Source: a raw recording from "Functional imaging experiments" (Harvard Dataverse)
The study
27 tethered flies expressing GCaMP6s and tdTomato in one mushroom body output neuron type (MBON03, MBON04 or MBON22) were each recorded in five 5-minute trials: alone, before, during, and 1 h and 2 h after a second fly entered the arena. Flies were single- or group-housed (inferred from file labels).

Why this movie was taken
It is trial 2 of 5 for one group-housed adult female, head-fixed on an air-supported ball, with the second fly in a waiting room, out of sight; trial 1, alone, is the control. Single-plane two-photon imaging of MBON22 (MBON-calyx) neurites; three panels of one field. Top, green: GCaMP6s (calcium). Middle: GCaMP6s dF/F, black (0 or less) through purple and orange to pale yellow (1 or more); F0 is each pixel's 20th percentile in this movie, with dim pixels damped. Bottom, magenta: tdTomato, calcium-insensitive structural marker. 300 frames, 1.00 s apart, each the mean of 8 raw frames; 0.386 µm/pixel. Aligned on tdTomato and smoothed; edges filled by reflection. Focal drift, deformation and bleaching are uncorrected, so changes shared with tdTomato may not be calcium. The authors excluded the first minute because laser-scanning onset appeared to affect fluorescence. No timed stimulus; walking is not shown.

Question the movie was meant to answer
What is MBON22 calcium activity like, over time and across its neurites, while the second fly is out of sight?

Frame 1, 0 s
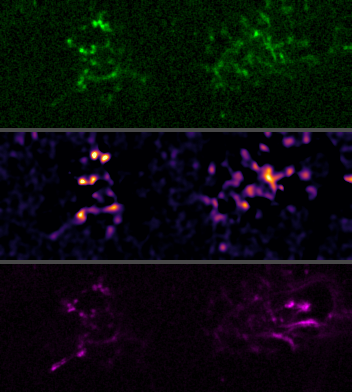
MBON22 is a mushroom body output neuron with dendrites in the calyx, the adjoining pedunculus and the ventral lateral horn, and axon terminals in the crepine on both sides (PMC4273437). The larger labelled cluster is therefore probably calyx, and the smaller one, about 70 µm away, probably lateral horn. Most MBONs sample Kenyon cell axons in the lobes; MBON22 can read Kenyon cells near their input end, where electron microscopy finds Kenyon cell synapses onto it (PMC6063995). Synaptic drive depolarises the neuron and lets calcium in, which GCaMP6s reports with a decay of a second or more, so single spikes are not resolved. tdTomato shows where membrane and cytoplasm are, whatever the calcium. With no timed stimulus and the partner hidden, the trial tests ongoing activity, perhaps shaped by odour, sound, walking or internal state.

Beaded varicosities in both clusters and one branch point in the larger are near or above a dF/F of 1, while the thick, strongly tdTomato-labelled processes of the larger cluster show little. This does not yet show where calcium is highest: F0 is taken over the whole trial, so neurite lying in an unusual place or depth also gains dF/F. Because scanning has just begun, a response to laser onset is a further possibility.

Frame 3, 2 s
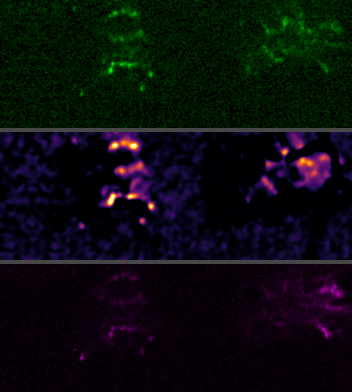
The labelled neurites appear about 13 µm from where they were, and no calcium event can be read from this interval. Within the first second both arbor clusters shift together by the same amount and tdTomato loses the thick processes seen at the start; a row of beads and a thin horizontal branch stand out in the smaller cluster. At 1 s two copies of the branch overlap, about 13 µm apart, and by 2 s one position remains, so the outer stretch that fades is the second copy rather than a neurite losing calcium. Muscle contraction or a posture change in the tethered fly could displace the brain like this, but so could the image alignment settling on a different match while the tissue is out of its usual depth.

GCaMP6s follows the same new shapes as tdTomato, and both are dimmer than at 0 s. The broad high-dF/F patch in the larger cluster probably marks neurite lying over pixels with a low baseline, not a local calcium rise.

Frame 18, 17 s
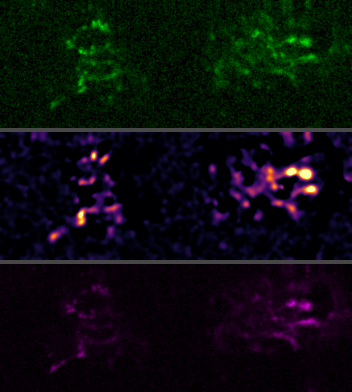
MBON22 shows no clear calcium transient here; where the arbor appears, and at what depth, still decides which neurites are sampled. From 2 to 10 s one position dominates, although faint second copies of the branches recur between 4 and 8 s. dF/F in the smaller cluster is nearly constant, so activity was probably steady or its fluctuations too small to detect. The larger cluster and one outlying bead brighten modestly, but slight focal drift could explain this.

At 11 to 14 s both markers show two displaced, weaker copies of the branches, as expected if the tissue, or its alignment, jumps between two positions within one averaged second. By 15 to 17 s the arbor is back where it was at 0 s, with a beaded loop and an oblique process also visible in tdTomato, and the view at 17 s closely resembles that first second. The jumps repeat the same fixed distances. Bouts of fly movement could do this, though walking is not shown and switching between two alignment matches would look the same.

The thick, tdTomato-rich processes now have some of the highest dF/F, probably because their pixels have a low baseline at this depth.

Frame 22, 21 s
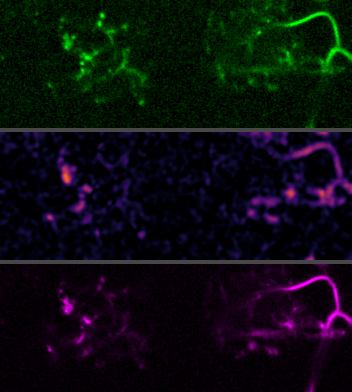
MBON22 comes into sharper focus rather than changing its calcium. Between 17 and 18 s the arbor keeps its place while tdTomato strengthens strongly in both clusters, and a thick, smooth neurite appears arching over the larger cluster and branching at its edge. Lacking beads, it is probably a main trunk carrying signals between dendrites and axon rather than a synaptic site.

From 18 to 21 s the trunk brightens in tdTomato as well as GCaMP6s, so its dF/F rise, from about 0 to a moderate level, reflects movement into focus. Nearby fine branches fade in both markers, as expected if they leave the plane.

Two kinds of labelled neurite now separate. The trunk, several clumps in the larger cluster and a beaded clump in the smaller one are rich in tdTomato. A forked branch and inner beads of the smaller cluster, and much of the fine mesh in the larger, carry roughly three times more GCaMP6s for the same tdTomato. Different resting calcium within one neuron could do this; a second labelled cell is another possibility.

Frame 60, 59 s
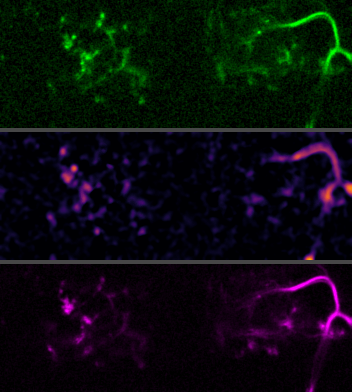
MBON22 shows its first shared calcium rise, while its neurites also move in depth. In the tdTomato-rich neurites of both clusters, GCaMP6s relative to tdTomato climbs by about 40% from 38 to 48 s, is high until 50 to 51 s, and falls back by 52 to 54 s; a second rise follows by 58 s. The trunk keeps strong tdTomato from 46 to 51 s as its dF/F peaks, and the GCaMP-rich forked branch stays flat, so focus does not explain it. A rise in synaptic drive that depolarises the whole trunk-linked arbor probably does, and a second or more of sensor decay fits its slow shape.

Depth movement explains other changes. The process descending from the trunk's branch point is prominent in both markers at 27 s, nearly lost at 40 s, back at 46 s and weak again at 53 s, while the thin horizontal branch tends to do the opposite. Slow posture changes or abdominal movements could cause this, so the one-way focus drift suggested at 21 s was too simple. The topmost beads of the smaller cluster follow the descending process in tdTomato as well as GCaMP6s, near a dF/F of 1 at 27 s and weak at 53 s, so they report focus. A laser-onset effect could still contribute to this first minute, but a steady decay would not produce these reversals.

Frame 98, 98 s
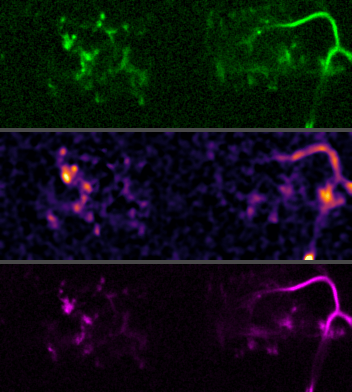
MBON22's calcium rises and falls together across both clusters in this interval. Around 65 to 66 s GCaMP6s relative to tdTomato is about 20% above its usual level in the tdTomato-rich neurites of the larger cluster and about 50% above in those of the smaller; by 72 to 74 s it is 15 to 20% below in both. It rises again by 80 s, sits near average from 90 to 95 s, and is up again by 98 s, when trunk, branch point and the tdTomato-rich bead clump are all elevated. The GCaMP-rich forked branch changes by only a few percent. Joint changes in two neuropils, probably calyx and lateral horn, fit depolarisation spreading through one arbor, though common input to both would look the same.

Depth movement continues beside this. At 84 s both markers lose the descending process as the horizontal branch sharpens; by 91 s the process has returned. At 72 s another neurite enters at the upper edge, so the plane has shifted, but trunk tdTomato stays near its usual strength and the dip is mainly calcium.

At 65 s, the horizontal branch and descending process are elevated together, so the two-depth alternation I proposed is not strict. A steady decay from laser onset cannot explain these late rises.

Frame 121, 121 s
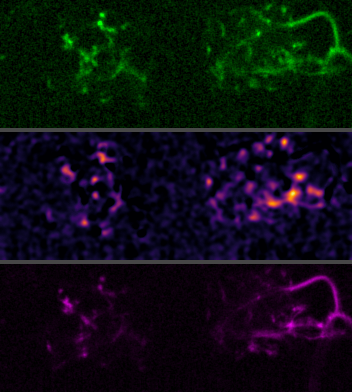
MBON22 holds a raised calcium level through most of this interval, even while its neurites move through at least three recurring views. GCaMP6s relative to tdTomato stays above average from 98 to 121 s in the tdTomato-rich neurites of both clusters, by about 5 to 20% in the larger and 20 to 40% in the smaller, with little change in the GCaMP-rich forked branch. Sustained synaptic drive could do this.

Raw dF/F hides the plateau because focus changes. At 98, 102, 113 and 117 s the trunk, branch point and descending process appear together with similar, moderate dF/F. At 109 s the descending process strengthens in both markers. At 106 s, and more strongly at 121 s, that process is nearly lost and the trunk dims while a mesh of fine branches sharpens in GCaMP6s and tdTomato. The trunk's dF/F near 0 at 121 s reflects its loss from the plane, since its GCaMP6s falls less than its tdTomato. The mesh approaches a dF/F of 1, probably because its pixels have low baselines. Repeated postural or abdominal movement could drive these views.

Intermediate depths would also explain why the two-depth alternation was not strict. In the smaller cluster, inner upper beads rise at 121 s with their tdTomato, so they report the shift.

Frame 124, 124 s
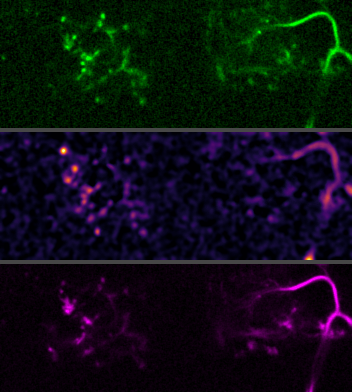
MBON22 has moved again along the depth axis, out of the fine-branch mesh and back to its main trunk, while its calcium eases from the preceding plateau. The mesh weakens in stages through 123 s and is largely lost by 124 s in GCaMP6s, with a parallel though less complete loss in tdTomato. Meanwhile the process descending from the branch point strengthens in both markers, and tdTomato now follows it faintly to the lower edge, where it brightens. This long, smooth course suggests a link leaving the calyx, probably axon or primary neurite, rather than dendrite. Its end nears a dF/F of 1, probably because it often drops out of focus and so has a low baseline.

The trunk does not depolarise here. Its GCaMP6s jumps between 123 and 124 s, but its tdTomato jumps in the same second by as much, after a partial recovery at 122 s, and the topmost beads of the smaller cluster come into view with them. Relative to tdTomato, GCaMP6s in the tdTomato-rich neurites falls slightly, toward its average, so the rise in trunk dF/F reports focus while synaptic drive is probably easing.

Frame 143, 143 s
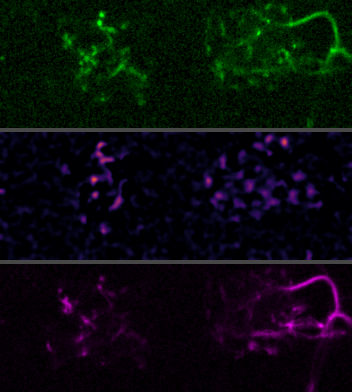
MBON22 shows a brief calcium lull, then moves in depth again. At 127 s, GCaMP6s in the trunk, branch point, descending process and the tdTomato-rich clump of the smaller cluster drops by about a quarter relative to tdTomato, and it is back by 129 s. tdTomato keeps the same view and strength throughout, and the GCaMP-rich forked branch barely changes, so this is neither focus nor a general loss of fluorescence. A short withdrawal of synaptic drive, or inhibition, followed by renewed depolarisation probably does it, within the sensor's speed. The fall includes both clusters; the topmost beads of the smaller cluster stay bright only because they belong to the GCaMP-rich neurites and are well in focus.

At 130 to 131 s a haze appears where there are no neurites, in both channels, so it is not MBON22 calcium; the recovery precedes it and remains once it is discounted.

Motion explains much of the rest. At 137 s the horizontal branch and nearby clumps rise, the branch sharpening in tdTomato; the trunk view returns at 140 s. By 143 s the fine-branch mesh is back and the trunk has thinned and dimmed in both markers, so its dF/F near 0 does not mean silence.

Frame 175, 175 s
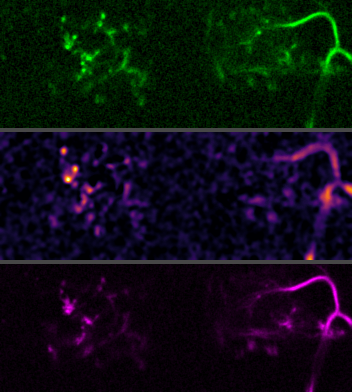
MBON22's calcium rises between two matching trunk views, then the arbor makes one of its largest excursions in depth. At 148 and 154 s tdTomato in the trunk is nearly identical, yet trunk GCaMP6s is almost a fifth higher at 154 s, and the tdTomato-rich clump of the smaller cluster rises with it. Relative to tdTomato, GCaMP6s climbs by 25% or more in both clusters from 145 to 149 s to 153 s, then falls by 157 to 159 s. This looks like another shared change in synaptic drive.

The fine-branch mesh then dominates at 159, 164 and 170 s, and most strongly at 167 to 168 s, when the trunk almost leaves the plane, the mesh nears a dF/F of 1 and the view resembles the one at 0 s. No calcium reading is safe at that depth. Trunk dF/F near 0 in every mesh view suggests that those dimmer views help set its baseline. Irregular postural or abdominal movement could drive this.

By 175 s the trunk, branch point and descending process are back in both markers, with dF/F like that at 154 s. The topmost beads of the smaller cluster approach 1 as their tdTomato sharpens with the descending process, so refocusing explains them better than local synaptic calcium. The mesh's repeated presence means it is not seldom in focus.

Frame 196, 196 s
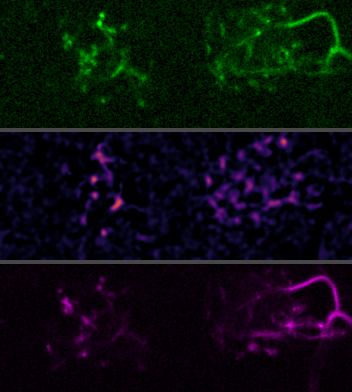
MBON22 is held near one depth for about 18 s, giving one of the longest windows so far for comparing its calcium. From 175 to 193 s the trunk keeps a similar, moderate dF/F. Relative to tdTomato its GCaMP6s is slightly raised, by about 10%, to 181 s and again near 185 s, and close to average from 187 s, so synaptic drive was probably fairly steady here. The topmost beads of the smaller cluster vary more: they fall by 179 s, recover by 185 to 189 s, then ease by 193 s. The process descending from the branch point fades and returns with them, in both markers, so slight refocusing explains this better than local synaptic input.

By 196 s tissue movement brings back the fine-branch mesh, while the trunk and descending process dim in both markers. The topmost beads lose nearly all their dF/F as they leave the plane. Compared with other moments at this depth, the tdTomato-rich neurites keep about average GCaMP6s, so no calcium fall is needed to explain the change.

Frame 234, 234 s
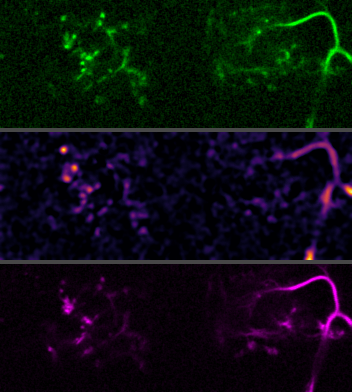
MBON22 goes through a long calcium lull across both clusters. The trunk view is back by about 199 s, and from then GCaMP6s in the trunk, branch point, descending process and the tdTomato-rich clumps sinks for about ten seconds, reaching roughly 40 to 50% below its usual level at 209 to 211 s. It recovers steeply between 212 and 217 s and overshoots slightly. tdTomato keeps showing the same structures at nearly the same strength, and the GCaMP-rich forked branch and inner beads hold level, so neither focus nor bleaching explains it. The ramp is slower than the sensor's decay, so it probably follows a gradual withdrawal of excitatory drive or a build-up of inhibition, then renewed depolarisation. Background also darkens somewhat toward the end of the lull, but in both channels, and allowing for it does not remove the fall. Falling this far below average means MBON22 was tonically active beforehand.

The mesh returns at 221 s, with calcium somewhat above average, and an intermediate view follows at 228 s. A shorter lull then reaches about 30% below average at 231 s and recovers by 233 s. At 234 s calcium is average; the topmost beads of the smaller cluster near a dF/F of 1 because they sharpen in tdTomato.

My 175 s pairing of mesh views with near-zero trunk dF/F was too strict: the trunk is low at 209 s without the mesh and modestly raised at 221 s with it.

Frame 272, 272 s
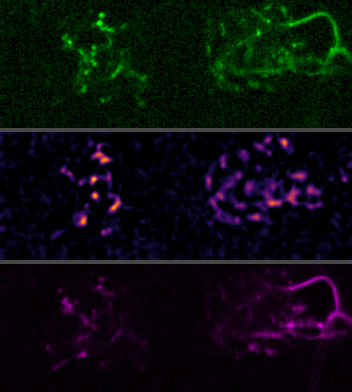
MBON22's calcium fluctuates modestly here while its arbor slides through closely spaced depths. Much of the trunk's dF/F follows focus: it falls from 234 to 247 s, returns at 253 s, drops by 259 s and partly recovers at 266 s, with trunk tdTomato about 10 to 15% weaker at both low points. Small posture or abdominal movements could do this. The topmost beads of the smaller cluster approach 1 at 234 and 253 s, when their tdTomato is also strongest.

Some changes go beyond focus. Relative to tdTomato, GCaMP6s in the tdTomato-rich neurites of both clusters dips briefly by about 20 to 25% near 237 and 249 s, then climbs to 15 to 30% above average by 270 to 271 s. Brief pauses and a later gain in synaptic drive could produce these, although at 248 to 249 s the plane is also shifting along the descending process.

By 272 s a larger shift brings in the fine-branch mesh and a different set of beads. The trunk dims in both markers and the descending process is nearly lost, so neither the mesh's high dF/F nor the trunk's near-zero value reports activity cleanly.

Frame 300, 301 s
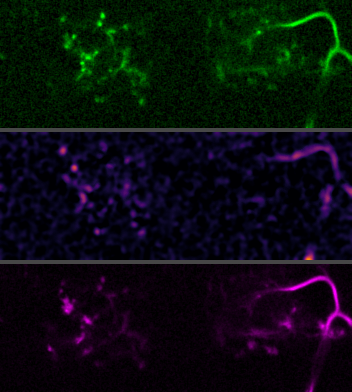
MBON22 ends the trial with calcium somewhat below average, its arbor still sliding in depth. The fine-branch mesh gives way to the trunk view by 277 s, as trunk and descending process strengthen in both markers. Trunk dF/F eases to near baseline by 292 s, when the horizontal branch sharpens and trunk tdTomato weakens, and is moderate again by 301 s; that cycle is mostly focus. Two smaller falls are not: near 284 to 286 s, and at 296 s, when trunk tdTomato has recovered but its GCaMP6s lags by roughly 15%. The tdTomato-rich clump of the smaller cluster is low with it, so drive to the arbor probably weakened briefly.

Two topmost beads of the smaller cluster approach 1 at 296 s, exceeding the trunk, then partly fall by 301 s. The distal descending process peaks with them in tdTomato, so they report refocusing rather than local synaptic input.

Across the trial, MBON22 shows slow calcium changes shared by both labelled neuropils while the partner is hidden, the largest being the lull from about 199 to 214 s. Motion distorts raw dF/F but does not produce these changes, which remain when views with the same tdTomato are compared.

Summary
MBON22 collects mushroom body signals in the calyx, where Kenyon cells synapse onto it, and also has dendrites in the lateral horn (PMC4273437, PMC6063995); the larger and smaller clusters are probably these two neuropils. Synaptic depolarisation admits calcium and brightens GCaMP6s, while tdTomato reports only where neurite lies. Until 17 s the arbor appears at another depth, jumping between fixed positions. From 18 s a smooth trunk, its branch point and a descending process form the usual view, which gives way to fine-branch mesh at 121, 143, 159 to 170, 196, 221 and 272 s. Small posture or abdominal movements probably drive this, and they dominate raw dF/F. Beneath them, GCaMP6s relative to tdTomato rises and falls together in tdTomato-rich neurites of both clusters. It is raised near 48 to 51, 66 and 98 to 121 s, dips briefly at 72 to 74, 127 and 231 s, and sinks from about 199 s to roughly half its usual level at 209 s before recovering by 217 s. tdTomato is nearly unchanged during these dips. By 301 s the arbor closely resembles its state at 124 s.

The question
The movie answers this largely. While the partner is hidden, MBON22 calcium is not steady: it fluctuates slowly, over a few to about fifteen seconds, across trunk, branch point, descending process and tdTomato-rich clumps. The two clusters move together within a second (correlation about 0.9 between views with matching tdTomato). Falls are deeper than rises (about 45% against 30% in the larger cluster), so the neuron is probably tonically active and sometimes loses drive or is inhibited; the movie does not show which. Across neurites, the forked branch, inner beads and topmost beads of the smaller cluster do not share the fluctuations, and the topmost beads' high dF/F (124, 175, 296 s) follows focus. Low dF/F does not mean silence, because F0 includes ongoing activity. The same fly's trial alone has similar, somewhat smaller fluctuations (standard deviation about 11% against 15%), so they do not require a hidden partner, and one pair of trials cannot show an effect of it.

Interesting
First, the lull from about 199 to 214 s spans two neuropils and builds over ten seconds, too slowly to be set by the sensor. Loss of Kenyon cell drive, inhibition, or a change of behavioural state could cause it. That calcium falls is well supported, its cause unknown; imaging Kenyon cells or the inhibitory neuron APL with MBON22, and ball tracking, would separate these.

Second, labelled neurites form two classes, in both clusters: one rich in tdTomato that fluctuates with the trunk, and one with about three times more GCaMP6s per tdTomato that stays nearly flat. The second could be another labelled cell, or a compartment with high resting calcium. The difference is clear, its cause unknown; single-cell labelling with the same driver would test it.

Third, the arbor returns to a few recurring depths. The fly may alternate between postural or abdominal states, which could themselves modulate MBON22, although calcium differs between visits to the same depth (raised at 121 and 221 s, average at 196 s). Recurrence is well supported, the cause only probable; synchronised body video and a GFP-only control would test it.

